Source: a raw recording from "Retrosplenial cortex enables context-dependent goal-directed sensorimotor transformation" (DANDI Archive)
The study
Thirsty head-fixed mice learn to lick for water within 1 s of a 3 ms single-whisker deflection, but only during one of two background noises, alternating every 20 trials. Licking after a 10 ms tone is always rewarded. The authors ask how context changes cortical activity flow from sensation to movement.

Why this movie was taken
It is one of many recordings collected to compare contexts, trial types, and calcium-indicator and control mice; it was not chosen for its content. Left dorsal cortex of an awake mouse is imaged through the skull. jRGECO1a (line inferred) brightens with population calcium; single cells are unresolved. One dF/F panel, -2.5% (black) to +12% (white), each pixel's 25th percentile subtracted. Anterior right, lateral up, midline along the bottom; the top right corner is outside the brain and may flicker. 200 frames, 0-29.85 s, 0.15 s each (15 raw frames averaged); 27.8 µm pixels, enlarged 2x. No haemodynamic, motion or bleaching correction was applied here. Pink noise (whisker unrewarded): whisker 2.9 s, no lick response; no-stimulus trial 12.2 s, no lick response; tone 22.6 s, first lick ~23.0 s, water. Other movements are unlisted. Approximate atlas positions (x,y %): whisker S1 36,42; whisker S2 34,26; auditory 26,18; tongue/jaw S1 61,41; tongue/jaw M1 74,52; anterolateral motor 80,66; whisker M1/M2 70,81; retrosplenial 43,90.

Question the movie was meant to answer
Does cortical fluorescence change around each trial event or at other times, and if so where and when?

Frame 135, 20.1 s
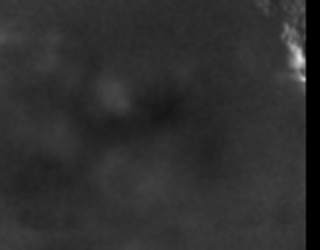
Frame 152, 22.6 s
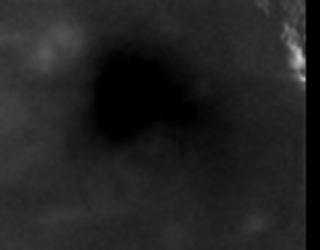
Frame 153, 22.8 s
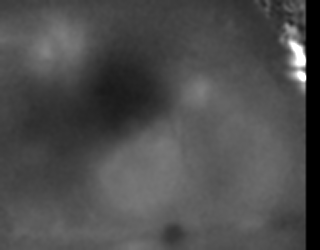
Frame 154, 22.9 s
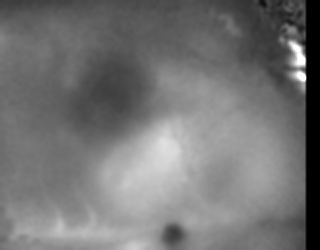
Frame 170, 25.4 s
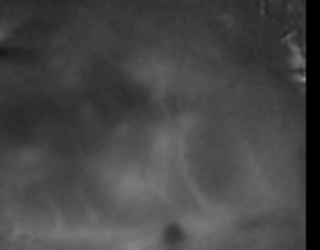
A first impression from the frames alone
Deep, sharply bounded trough over whisker S1 forms before the tone and fills last. Seen: a dark core is present by 22.1 s and by 22.6 s covers whisker S1 below the -2.5% floor. At 22.8 s limb S1, frontal cortex and a focus beside tongue/jaw S1 rise, while the remaining trough is centred nearer whisker S1 and has a straight boundary with the limb block. It is still the lowest region at 22.9 s. Inference: synchronous neuronal silence fits the fast reshaping better than blood volume alone, and the anterolateral part refills before whisker S1. Movement-related suppression may delay the refill, but cannot explain a trough that began before the tone unless preparation started early.

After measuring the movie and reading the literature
Brief quiet patch in whisker cortex before tone
A patch of whisker-touch cortex in an awake mouse dimmed for about half a second around a tone, starting before it; patches like it came and went in every calcium movie opened, and meeting the tone was no more than chance would give.

A patch over whisker and lateral S1 really does go dark before the tone. From 21.6 s a low region drifts over S1; at 22.05 s its core is beside whisker S1, and from 22.35 s it is on the display floor. Frames 148-150 precede the tone; the spread to tongue/jaw S1 is in frame 152, just after it. Noise, image shift and repeated frames do not explain it. Its depth and edge are hidden by clipping.

The other claims weaken against other moments. The straight border with the limb block lies within about 1% of image height of the same place in 11 of 11 other frames with a bright limb area, so it belongs to that area. The late filling is under one frame, exaggerated by clipping, and shared by visual cortex. A dark residue over whisker S1 also follows the tone in the second session, where only a shallow trough came first; it is missing at two non-trial movement onsets, so it may go with the tone or lick. Old trough plus ordinary lick wave is enough.

What is the trough? Comparable patches appear over visual and lateral S1 cortex in this movie, and in 5 of 5 calcium movies from 4 mice; 0 of 200 tdTomato frames show one. Speed, locality and this control favour a drop in neuronal activity over blood volume. That is an inference: there is one control mouse, no spiking, no haemoglobin channel.

I first thought such troughs belong to stillness. A movement proxy outside the brain supports this in both PB176 movies (38/140 low-motion against 4/60 high-motion frames; 48/141 against 6/59), but PB189 and PB178 go the other way and PB188 is flat. After removing the field median it fails in the main movie as well. The claim is therefore limited to absolute dimming in this mouse.

Is it tied to the tone? A whisker S1 trough came within 0.75 s before 1 of 4 tones and 4 of 17 trial times, 4.1 expected by chance. Such troughs are rare in this movie (two episodes), so this single coincidence stands out, but other tones do not repeat it. A weak link cannot be excluded with four tones.

The source paper, in the passages read, averages trials, subtracts 250 ms of baseline and treats pre-stimulus activity as correlations. Local deactivation of V1 or whisker S1 in awake rodents is already known from electrical recordings and local spontaneous patterns from voltage imaging. This is a clear example of a known kind. Unclipped, blood-corrected data with spiking and face video would settle the cause.

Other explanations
1. Blood volume, about 0.1: signal is uncorrected, vessels change brightness slowly here (frames 114-119), and the control is one mouse with no lick or tone trial in its clip. Against: over 2% fall in 0.3 s, return in one or two frames, local patch, 0 of 200 tdTomato frames. 
2. Preparation or anticipation tied to tone or lick, about 0.08: for it, the event lies just before this tone and whisker S1 troughs are rare in this movie (base rate 0.08 for a 0.75 s window, 0.05 in still windows). Against: 1 of 4 tones, 4 of 17 trial times v 4.1 expected; a lateral S1 dip of -3.1% also precedes the no-stimulus time at 12.2 s. With 4 tones a weak link cannot be excluded. 
3. Tone-evoked suppression adding to frame 152 only, about 0.2 as a contributor, not exclusive: tongue/jaw S1 falls just after this tone, but not after the tones in the second PB176 session (-0.9, -0.9%) or PB189 (rising). 
4. Movement-linked suppression, about 0.05 for this event: image was steady until 152-153, though troughs do occur during motion in other mice. 
5. Motion, bleaching or display, about 0.02.

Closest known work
Nearest: PMC6331430 (opened by keyword), review of cortical states of wakefulness: large slow fluctuations in barrel cortex in quiet wakefulness, and local activation or deactivation, with V1 and wS1 in different states (citing Fernandez 2017 and Vyazovskiy 2011, not opened). Same: local, awake, V1 and wS1 separately. Differs: membrane potential/LFP; left as new only the calcium-image view of single area-sized pauses, whose link to stillness I could confirm only in PB176. 
PMC10015011 (opened): awake voltage imaging, 1-4 Hz power and many local wave patterns; differs: phase patterns, no task. 
PMC8285666 (opened): orofacial cortex deactivated after a whisker stimulus, in calcium and firing; differs: evoked, averaged, not whisker S1. 
PMC9876570 (abstract only): cortical deactivation around awake hippocampal ripples; a possible cause, not testable here. 
PMC12119086 (opened): haemodynamic occlusion can match sensor-size signals; the main caution.

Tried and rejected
Motion or repeated frames: rejected. Straight edge as a property of the trough: rejected. Lingering suppression from 'fills last': not supported; whisker S1 rises less than limb and frontal cortex at other onsets too (+3.0 and +2.2% v limb +4.9 and +5.5%), although auditory and visual areas rise as little or less in some. Spatial correlation of the 152-154 rise with five other onsets: 0.64-0.79. 'Troughs vanish with movement': a limb-brightness split agreed in 5 of 5 movies (e.g. 42/140 v 3/60) but is circular; an independent proxy agreed only in the two PB176 movies, so the general claim was dropped. Raw tdTomato block drop of -5.1%: the largest is -2.0% once the corner is masked. 
Projection/averaging/excerpting: averaging 15 raw frames blurs events under 0.15 s but cannot make a patch lasting 3+ frames; subtracting a per-pixel constant (25th percentile) shifts depth, not timing; the -2.5% floor flattens the core and makes its outline look sharp; a 30 s excerpt chosen around trials makes one coincidence easy to find.

